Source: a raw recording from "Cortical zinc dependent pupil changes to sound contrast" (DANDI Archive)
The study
The authors play background sounds of equal mean level but low or high contrast (narrow or wide spread of sound levels) to awake head-fixed mice, image auditory cortex and film the pupil. They ask whether contrast changes pupil diameter and whether this depends on zinc released at cortical synapses, using the extracellular zinc chelator ZX1, ACSF vehicle, and mice lacking the vesicular zinc transporter ZnT3.

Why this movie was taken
It is one trial of many, across genotypes, infusions and both contrast orders. The mouse is a ZnT3 knockout (female, 51 days) after ZX1 infusion into the cortex. Right auditory cortex is imaged by two-photon at 5 frames/s; viral GCaMP6f (CaMKII promoter, mainly excitatory neurons) brightens as calcium rises with firing. Left: fluorescence. Right: dF/F against each pixel's 25th percentile in the clip, -7.5% (black) to +166.5% (white); field-wide mottling there can be depth shifts. No sound 0-4 s; random chords (5-52 kHz) at low contrast (50-60 dB) 4-14 s, high contrast (40-70 dB) 14-24 s; then no sound to 33.8 s. The authors' motion-corrected copy, smoothed over three frames; no bleaching correction by the compilers. Eye not shown; scale not recorded.

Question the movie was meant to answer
Does activity in the imaged cells change with sound or its contrast in this mouse, and if so which cells and when?

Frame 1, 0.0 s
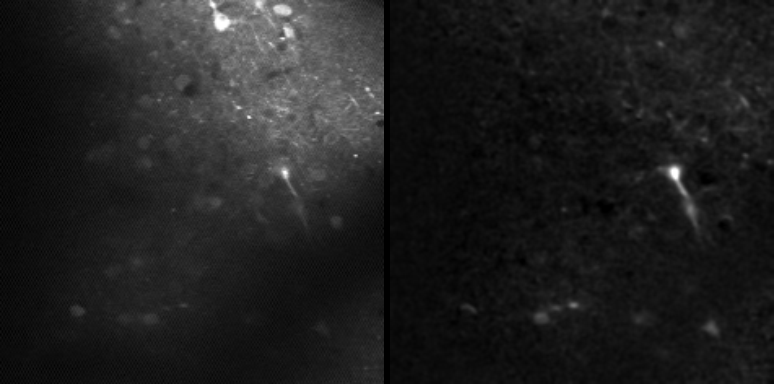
Excitatory neurons in this patch of auditory cortex integrate thalamic and local cortical input. When they spike, calcium enters the soma and dendrites and GCaMP6f brightens, then fades over hundreds of milliseconds, so brief bursts blur together at 5 frames/s. In other work, zinc co-released with glutamate inhibits NMDA receptors yet raises the gain of sound responses in auditory cortical principal neurons, and ZX1 leaves those responses unchanged in ZnT3 knockouts (PMC5876454). Without ZnT3, this mouse cannot load zinc into synaptic vesicles, so ZX1 has little synaptic zinc to bind. The trial is therefore a control: any change between low and high contrast should not depend on that zinc.

No sound is playing yet, and few somata are active. One neuron is strongly active: its compact bright body and the tapering process below it, probably a dendrite, stand far above their own baseline together, as expected if calcium is raised throughout one cell. A few cells and short process segments deeper in the dim area are modestly raised. The neuropil of the bright tissue sits about 13% above its baseline, which may be background synaptic activity, although uncorrected bleaching could also raise the first frames. The brightest somata in raw fluorescence barely register in dF/F, so their brightness probably reflects strong expression or resting calcium rather than current firing. This activity cannot be a response to the chords; it may be spontaneous or linked to arousal or movement.

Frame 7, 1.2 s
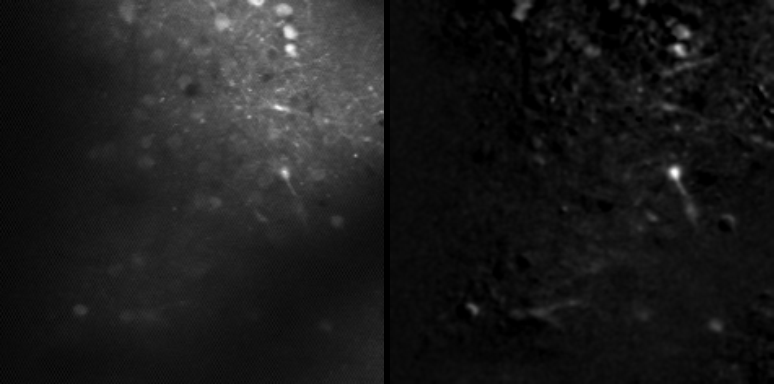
The brain has probably shifted in depth under the objective, so this interval shows a new slice of cortex more than new firing. Between about 0.8 and 1.2 s, the large bright neuron near the upper edge fades along with its process, while neighbouring somata, thin neurites and a dark, vessel-like line come into view. Calcium can brighten a cell already in the plane, but it cannot bring in a vessel or swap one set of cells for another. An awake mouse moving or shifting posture is a likely cause, though its body is not seen. The paired somata that now stand out in dF/F therefore cannot be counted as active.

The neuron with the tapering process keeps a bright soma while its process dims, as either falling dendritic calcium or a process leaving the plane would produce. Its soma was already more than 100% above baseline before the shift, with the surrounding landmarks near their usual depth, so a baseline taken out of focus is unlikely to explain the signal; sustained firing is the better reading. The chords have not started, so none of this is sound-evoked.

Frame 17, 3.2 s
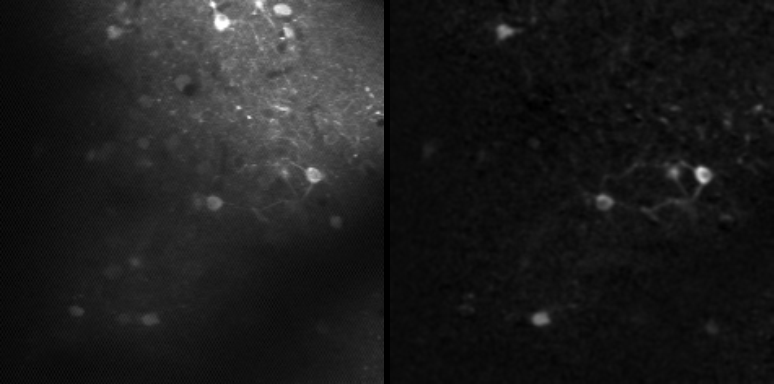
Several excitatory neurons fire in the silence before the chords. Between 2.8 and 3.2 s, the soma beside the neuron with the tapering process, a second farther across and a third near the upper edge brighten almost together. The first two already sat dimly in the plane and surrounding landmarks hold still, so here, unlike at 1.2 s, calcium entry explains the change better than a depth shift. The dF/F signal forms a ring although these somata have no dark centre at rest, so some GCaMP6f is probably nuclear and the ring marks calcium rising in the cytoplasm ahead of the nucleus. Fine branches light up with the somata, probably dendrites carrying spike-driven calcium. The near-coincidence suggests shared input or an arousal or movement signal, but one event cannot show that the cells are connected.

The tapering-process neuron dims in soma and process, which fits falling calcium, although a small focus change remains possible. A deep soma rose more gradually, by about 2.6 s, and stays bright. Any later sound response must therefore exceed this spontaneous firing.

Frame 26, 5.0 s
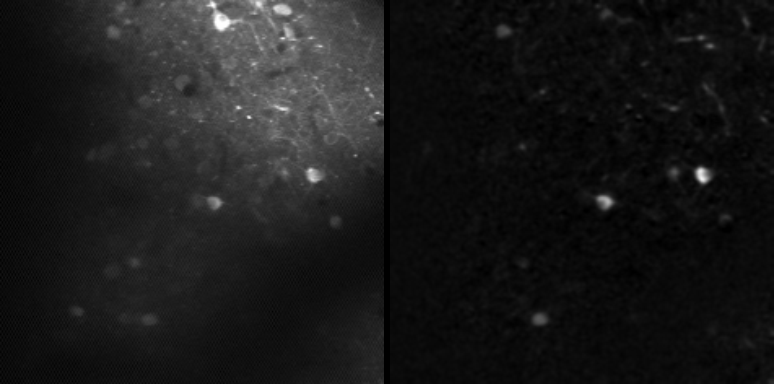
The two neurons that began firing before the chords keep spiking, and their calcium peaks at about 3.8 s. Both somata and their dendrites were already brightening at 3.2-3.6 s, too early for the three-frame smoothing to have carried sound-evoked signal back, so this burst is spontaneous. It declines after the chords begin, and no other soma clearly switches on in the first second of low contrast.

The dendrites fade almost completely by 4.8 s while the somata stay bright. Thin processes clear calcium faster than a soma because of their high surface-to-volume ratio, but a depth shift probably contributes: other neurites enter the upper region and the somatic rings become lopsided. Those neurites therefore cannot be counted as sound-driven axons or dendrites. The neuropil signal of the bright tissue climbs alongside the burst from about 3.0 s, crests near 4.0 s and then falls by several per cent during the first second of chords, so sound onset at low contrast evokes no visible rise in it. The upper-edge soma has dimmed since 3.2 s, consistent with its firing having subsided.

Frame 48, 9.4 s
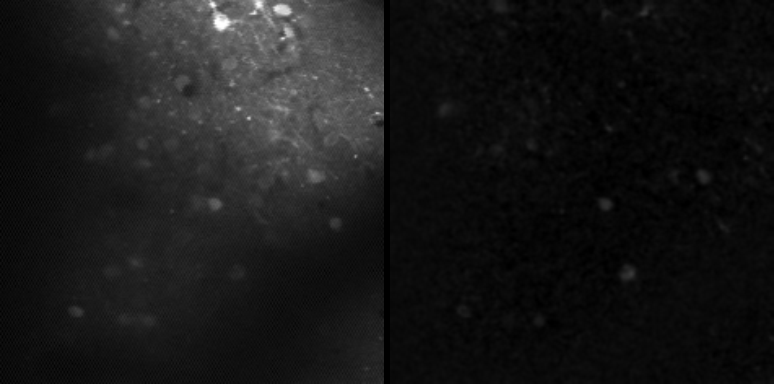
Low contrast brings no coordinated rise in firing; instead, the pre-sound activity runs down. The two neurons that burst before the chords lose calcium slowly from 5.0 to 8.6 s, far longer than GCaMP6f needs to decay after a brief burst. They probably kept spiking at a falling rate, although in other work GCaMP that had entered nuclei reported wider, slower transients after long expression (PMC9699699). The deep soma fades too.

One deeper neuron is the best candidate for new firing. It is barely visible at 5.8 s, then clear by 6.4 s, with a triangular, pyramidal-like soma and a faint process, probably its apical dendrite. Its calcium peaks near 6.8 s, about 55% above baseline, then declines. That is about 2 s after sound onset, so one trial cannot separate a chord-driven response from spontaneous firing. A dim soma far across the field starts rising at about the same time, more weakly, and peaks near 8.0 s.

The somata that flash at 5.6 s appear as deeper cells darken together and are already fading at 5.8 s, so they mark a brief depth shift, not firing. From about 6.4 s the landmarks hold still, so the weak, field-wide dimming that bottoms out near 9 s is better read as neuropil activity running down. The pupil, recorded with the trial, narrows over the same period, from 97% of its pre-sound size at 6-8 s to 76% at 8-10 s, so falling arousal may contribute.

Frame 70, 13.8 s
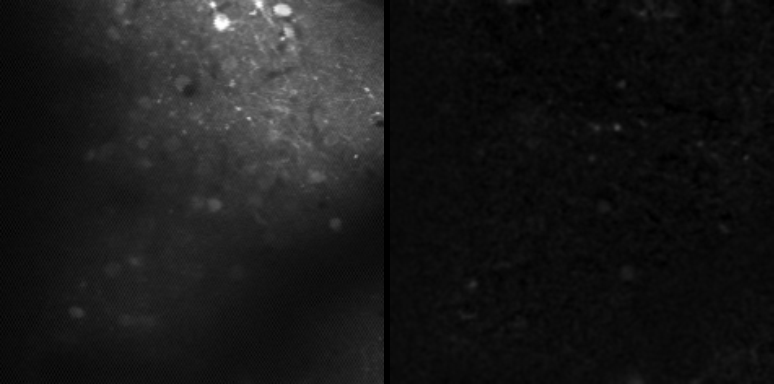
Firing in this patch runs down further as low contrast continues, so steady chords alone are not keeping these excitatory neurons active. The three somata still clearly raised at 9.4 s lose calcium over several seconds. The one nearest the bright tissue is almost gone by 11.6 s, while the middle and deep ones linger faintly to 13.8 s. A decline this slow, without new peaks, probably reflects sparse, falling spiking. Adaptation to the chords is possible, but much of this activity began before sound. The pupil, recorded with the trial, stays at about three quarters of its pre-sound size, so low arousal is another.

No soma convincingly switches on, but two small structures do. A spot smaller than a soma, deep in the dim region, rises within about 0.6 s to a peak at 11.2 s and decays over the next second or so, while the soma beside it stays level. That is the course of a calcium transient, in a dendrite cut across or the cap of an out-of-plane cell. Branching neurites in the far corner brighten together from 12.0 s, peak near 12.8 s and are nearly back to baseline by 13.8 s. The landmarks elsewhere hold unusually still, so calcium explains these better than movement. The network therefore approaches high contrast from a quiet state and in a steady plane.

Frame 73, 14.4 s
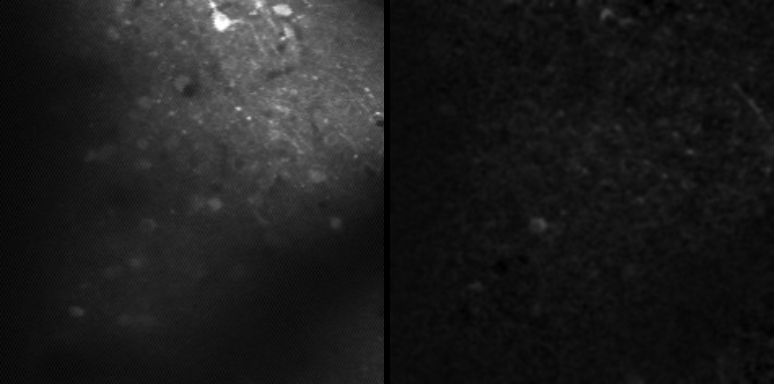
Synaptic activity rises across the patch as the chords step to high contrast. The neuropil, the mesh of dendrites and axons between somata, brightens by roughly 5-8% in bright and dim tissue alike between 13.4 and 14.4 s, mostly after the step, several times more than any 1 s change from about 6 s on during low contrast. The bright tissue's landmarks hold still until 14.4 s, so calcium explains this better than movement. In two other mice's trials with the same step, the neuropil rose as well, whereas in three trials stepping to low contrast it rose little or fell. Greater sound-driven input, in boutons and fine dendrites, is the likely cause, and because this mouse lacks vesicular zinc, such a rise does not require it. A startle or arousal response to the change could contribute.

One excitatory neuron is the first somatic candidate. Its soma, in the dim tissue below the bright region, is not distinguishable at 13.8 s, appears faintly at 14.0 s and forms a clear ring by 14.2-14.4 s, over 20% above baseline, as expected if spiking raises cytoplasmic calcium first. The faint signal at 14.0 s may be later signal carried back by the smoothing. One coincidence cannot establish that sound drove it, and below-baseline holes around deep somata at 14.4 s show that the plane there is starting to move. Most somata stay unchanged and the two lingering ones fade, so the broad response is in neuropil, not in many cell bodies.

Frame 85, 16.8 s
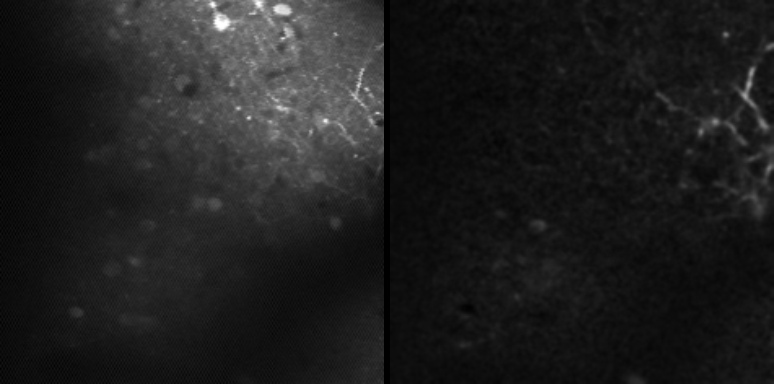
A branching set of dendrites at the far edge of the bright tissue takes up calcium, the strongest focal event since high contrast began. A lower branch and an edge segment are faintly raised by 15.2-15.6 s, then several more branches brighten together at 16.4 s and further at 16.8 s. The lower branch leads toward a blurred body at the edge, probably a partly out-of-focus soma, whose signal climbs steadily from just after the contrast step to nearly 30% above baseline by 16.8 s; other branches probably belong to somata outside the plane. Spikes would reach all branches within milliseconds, so this slow build-up suggests repeated firing or local dendritic input. The neuropil around them also surges from 16.4 s.

The plane did shift at 14.6-15.2 s, when extra somata appeared near the upper edge, but they fade by 15.6 s. The vessel-like line and main somata then hold fairly steady while the branches brighten, favouring calcium. The blurred body is a second candidate for the contrast step because its climb starts so early, but the strong dendritic brightening comes over 2 s later, so sound is not shown to be its cause. The pupil, recorded with the trial, has widened from 75% of its pre-sound size to 95% in the first 2 s of high contrast, so rising arousal is a rival drive. The candidate soma from 14.4 s stays weakly raised after the shift, and most other somata remain quiet.

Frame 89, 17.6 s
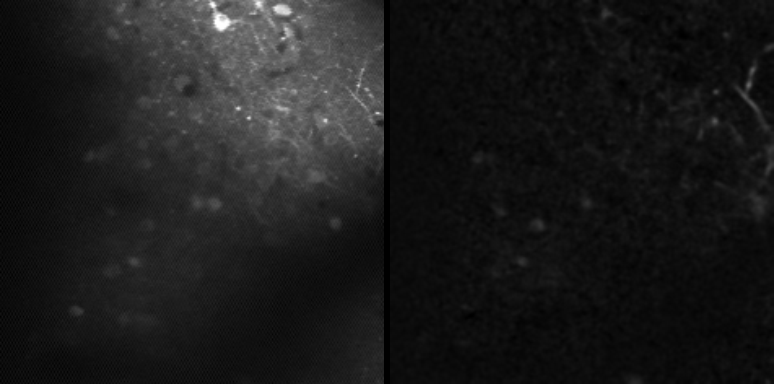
A surge of neuropil activity peaks and collapses while the high-contrast chords continue. The mesh of fine processes in the bright tissue crests near 17.0 s, about 15% above baseline and densest around the far-edge dendrites, then falls to about 4% by 17.6 s with the landmarks still. Shared synaptic input therefore fluctuates within the sound. The far-edge dendrites lose calcium with it: the thinnest branches are nearly gone by 17.4 s and the thicker forked branch is dim but visible at 17.6 s, as expected if calcium is pumped and buffered away once firing or local input subsides. Thin processes clear it fastest, and the speed suits GCaMP6f decay.

Several dim somata in the deeper tissue brighten together at 17.2-17.4 s, and most weaken again by 17.6 s. This resembles a population response, but the fall is quick for somatic GCaMP6f, and a below-baseline patch beside a deep soma fades over the same frames, favouring a small local movement. The candidate soma from 14.4 s stays weakly raised throughout, so it remains the better somatic candidate, though unproven.

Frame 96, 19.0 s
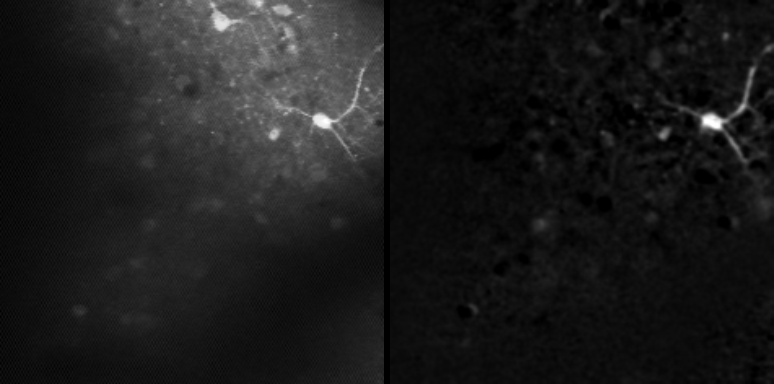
One excitatory neuron beside the far-edge dendrites becomes strongly active, but its full appearance also depends on tissue movement. At 18.4-18.6 s its upper dendrite, short lower branches and dim soma brighten together while the vessel-like line and upper somata hold nearly still, so renewed spiking with calcium entry is the better explanation. From 18.8 s, and clearly at 19.0 s, the plane shifts: familiar somata leave below-baseline holes, a small soma appears nearby, and the lower branch is replaced by a straighter one. The soma's final brightness therefore mixes calcium with better focus.

The upper dendrite now joins this soma, so at least some of the dendritic event at 16.4-16.8 s probably came from this neuron, firing below or above the plane.

The candidate soma from 14.4 s also rises by 18.4-18.8 s, then fades with the shift. Both rises come over 4 s after the contrast step, so a fluctuating, possibly spontaneous or movement-linked drive remains as plausible as sound, and most other cells stay quiet.

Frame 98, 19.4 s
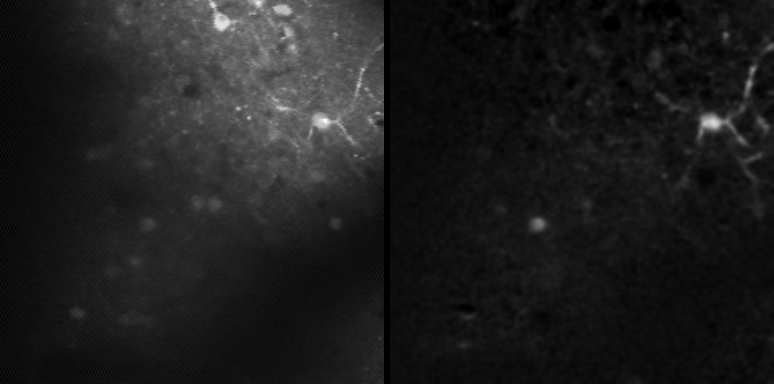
The active far-edge neuron still holds raised calcium as the tissue moves back toward its earlier depth, which strengthens the case that it really fired. Up to 19.2 s it lies in the shifted plane, with a very bright soma. By 19.4 s the paired somata in the dim tissue have returned and filled their below-baseline holes, the small neighbouring soma has gone, and the lower branches seen before the shift are back. The neuron's soma is dimmer but still well above baseline, as are its dendrites, so focus alone does not explain its signal. The dimming mixes the plane's return with any fall in calcium.

The returning pair sits near baseline, whereas a deep soma, probably the candidate from 14.4 s, is now compact and clearly raised. Its earlier fade was therefore probably mostly loss of focus. Two active cells among quiet neighbours suggest sparse somatic firing during high contrast, even though the neuropil around them stays above its low-contrast level. A few remaining dark patches show that the return is incomplete.

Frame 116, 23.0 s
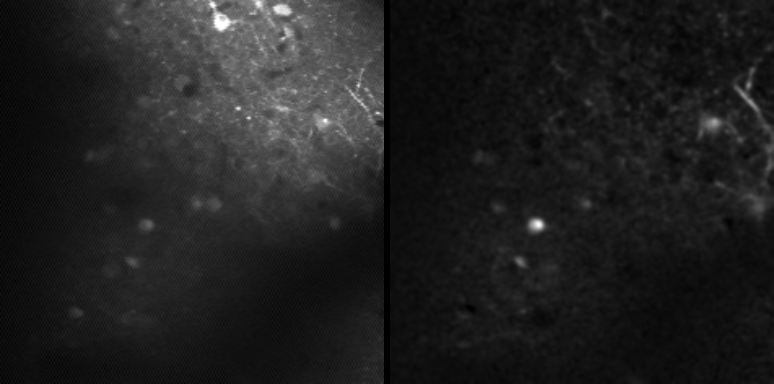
The deep soma I have followed since 14.4 s keeps gaining calcium, in steps, and by 23.0 s stands about 100% above baseline, twice its level at 20.0 s. Its climb continues as neurites elsewhere swap in and out of focus, so movement is unlikely to explain all of it; repeated spiking probably adds calcium faster than the cell clears it. This growth 6-9 s after the contrast step fits sustained firing better than an onset response, but cannot show that sound drives it. The neuropil also climbs gradually in bright and dim tissue, and the pupil, recorded with the trial, is widest at 20-22 s, 116% of its pre-sound size. In other work, arousal depolarised auditory cortex before a later hyperpolarisation (PMC5883328), so arousal and sound are confounded here.

The far-edge neuron loses calcium from 20.0 to 21.8 s, thin dendrites first, then its soma and branches brighten at 22.4 s and dim again. Renewed firing is possible, but its upper dendrite trades prominence with a straight neurite crossing it, so depth movement contributes.

That neurite appears to continue down toward the blurred edge body, which rises again from about 21.6 s, probably one neighbouring neuron, active but partly out of focus. A small deep soma rises at 23.0 s alongside several weak ones, perhaps through the same movement. Somatic activity remains sparse.

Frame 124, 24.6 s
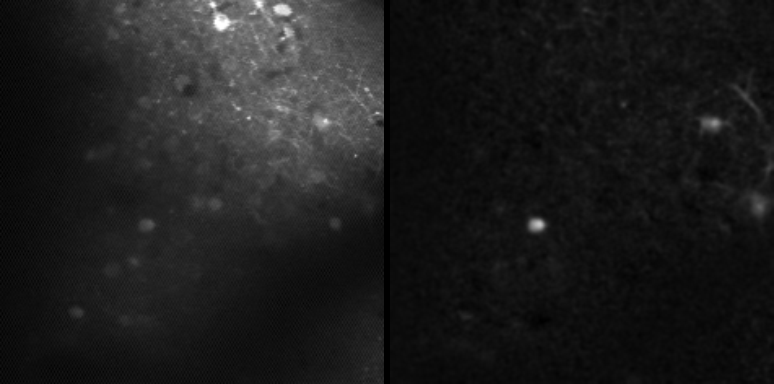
Synaptic activity drops across the patch when the high-contrast chords end at 24.0 s. The neuropil signal, which peaks close to 24.0 s in the bright tissue, falls by more than half within about 0.6 s, from roughly 16% to 6.5% above baseline there, and the dim tissue falls with it. The landmarks hold still, so loss of sound-driven input explains this better than depth. A peak that begins at 23.4-24.0 s, before offset, would also be falling on its own, so one trial cannot assign all of the drop to silence.

No new soma switches on, so there is no somatic offset burst. The deep soma followed since 14.4 s is brightest at about 23.8 s and has lost about a fifth of its signal by 24.6 s. Because somatic GCaMP6f signal outlasts spiking, 0.6 s of silence is too short to tell whether its firing depended on sound.

The far-edge neuron and its blurred neighbour keep raised somata while their thin processes fade. The straight neurite is already weakening by 23.8-24.0 s, so the end of sound probably did not start its decline; faster calcium clearance in thin processes explains it. The small deep soma that rose at 23.0 s is almost gone by 23.6 s, as are the weak ones beside it, which strengthens the movement explanation.

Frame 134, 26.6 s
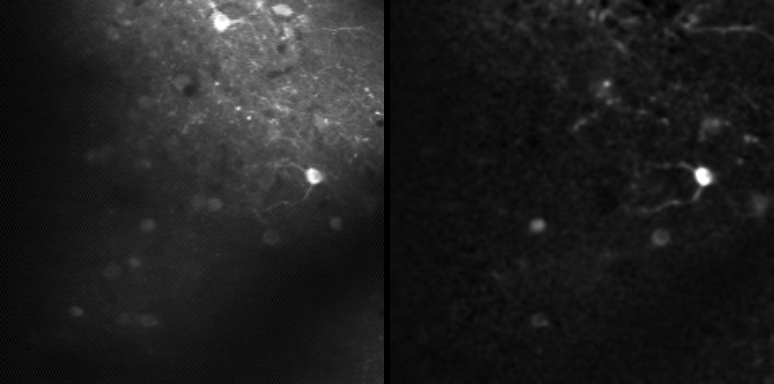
One excitatory neuron at the lower margin of the bright tissue starts firing strongly in silence. Its soma is not clearly raised at 25.6 s, forms a ring with two faint dendrites by 26.0 s, and both soma and dendrites keep brightening through 26.6 s. The growth points to repeated spikes adding calcium. The ring fills within about half a second, and does so in raw fluorescence below its display limit, so calcium probably rises in the cytoplasm first and then in a nucleus that also contains GCaMP6f. A faint body already lay about there and nearby somata hold still, so calcium explains this better than focus. Starting over 1.6 s after the chords ended, it is late for a typical offset response and may be spontaneous or arousal-linked.

Beaded neurites and a long upper process also brighten from about 26.0 s, and a second ring-shaped soma appears below by 26.6 s. Shared drive is possible, but changes around the upper-edge neuron suggest some depth shift.

The deep soma followed since 14.4 s and the far-edge neuron dim gradually. Their firing has probably fallen, but one trial cannot link that to sound ending.

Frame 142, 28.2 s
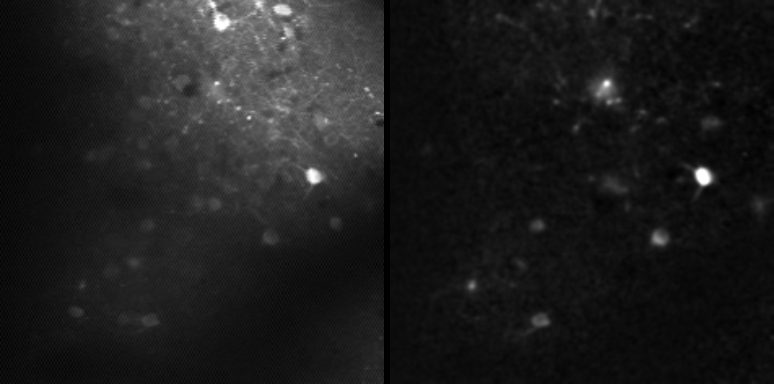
The neuron at the lower margin of the bright tissue is past its first peak, and its firing has probably slowed. Its dendrites are still visible along their length at 27.2 s, then fade from their far ends inward until only stubs remain at 28.2 s. Its dF/F stays at or near the display limit, but in raw fluorescence the rim of the soma loses about a fifth of its brightness between 27.6 and 28.2 s, so its calcium is falling too, with thin processes clearing fastest. A slight tilt may contribute, since other fine processes appear beside it at 27.2-27.6 s and then vanish.

The ring-shaped soma below it rises to about 27.2-27.4 s and then dims, consistent with a separate burst. In the bright tissue, a blurred body around a bright point builds up over about 2 s, probably an active cell partly out of focus. Deeper, a soma with a short process and a small spot begin to brighten together at about 27.8 s while the soma between and beside them stays level and the local landmarks hold, so calcium explains both better than movement. The spot lies where one flared at 11.2 s, so the same structure is probably active again.

The deep soma followed since 14.4 s keeps fading. Several cells are thus active in silence, over 2 s after the chords, which weakens any claim that sound drove the earlier sparse somatic firing.

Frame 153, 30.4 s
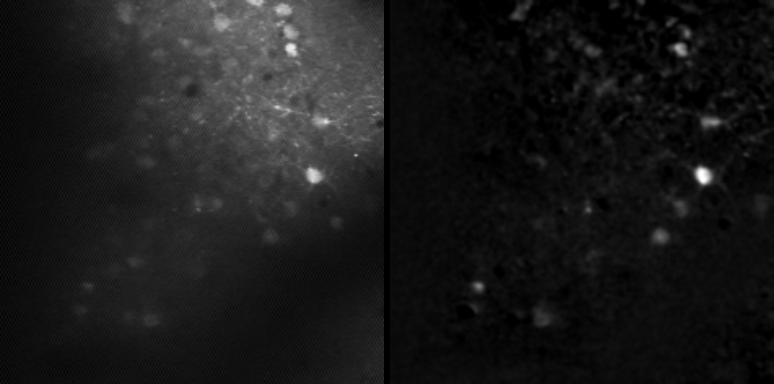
Two excitatory neurons fire again in silence. The deep soma with a short process fades until about 29.2 s, then brightens clearly by 29.6 s and stays raised at 30.0 s while nearby somata hold still. The small spot that brightened with it at 28.0 s has peaked near 28.8 s and dims meanwhile, so the two follow separate courses and are probably different cells.

The neuron at the lower margin renews its firing at almost the same time. The raw brightness of its soma rim sags until about 29.0 s, then rises by nearly a fifth by 29.6 s, and its dendritic stubs lengthen again, so its calcium was not simply held high but topped up by new spikes. The blurred body in the bright tissue and the ring-shaped soma lose calcium slowly, as their activity subsides.

By 30.4 s the cortex has shifted in depth, much as at 1.2 s: the large upper-edge neuron fades, the vessel pattern changes, and other somata and neurites enter. The newly bright somata cannot be counted as firing, nor the margin neuron's dimming and lost stubs as calcium clearance.

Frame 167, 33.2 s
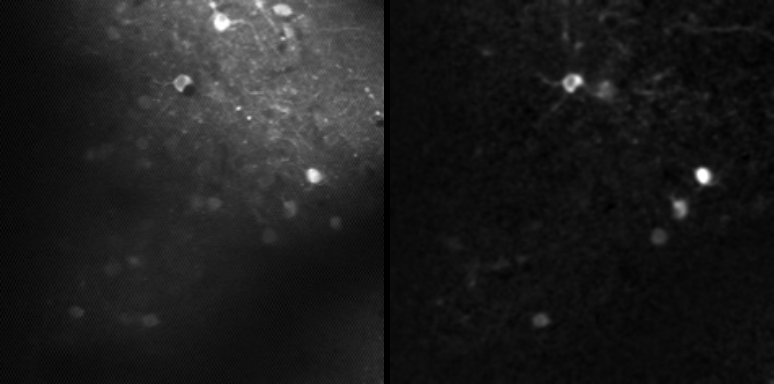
Two excitatory neurons begin firing more than 8 s after the chords ended, once the cortex has settled back near its earlier depth. The neuron against the round, dark vessel-like gap already shows a faint body in raw fluorescence from 31.4 s, near baseline in dF/F. It forms a weak ring by 32.8 s and a bright one with thin dendrites by 33.2 s. A soma just below the margin neuron rises over the same frames, and the blurred body in the bright tissue gains calcium again. The vessel-like gap and neighbouring somata hold still, so calcium entry explains these better than focus. Their near-coincidence, with neurites brightening nearby, suggests shared input, as in the burst before the chords.

The margin neuron dims with the shift and recovers by 31.2 s, so that dip was mostly movement. It then falls by about a third by 31.8 s with the plane settled, and rises again from 32.2 s, so it probably keeps firing in bouts rather than steadily.

Such strong somatic activity in silence shows that cell bodies here fire sparsely whether or not sound is on. The pupil, recorded with the trial, averages 105% of its pre-sound size at 30-32 s, below its high-contrast peak of 116%, so a large arousal surge before these bursts is not evident.

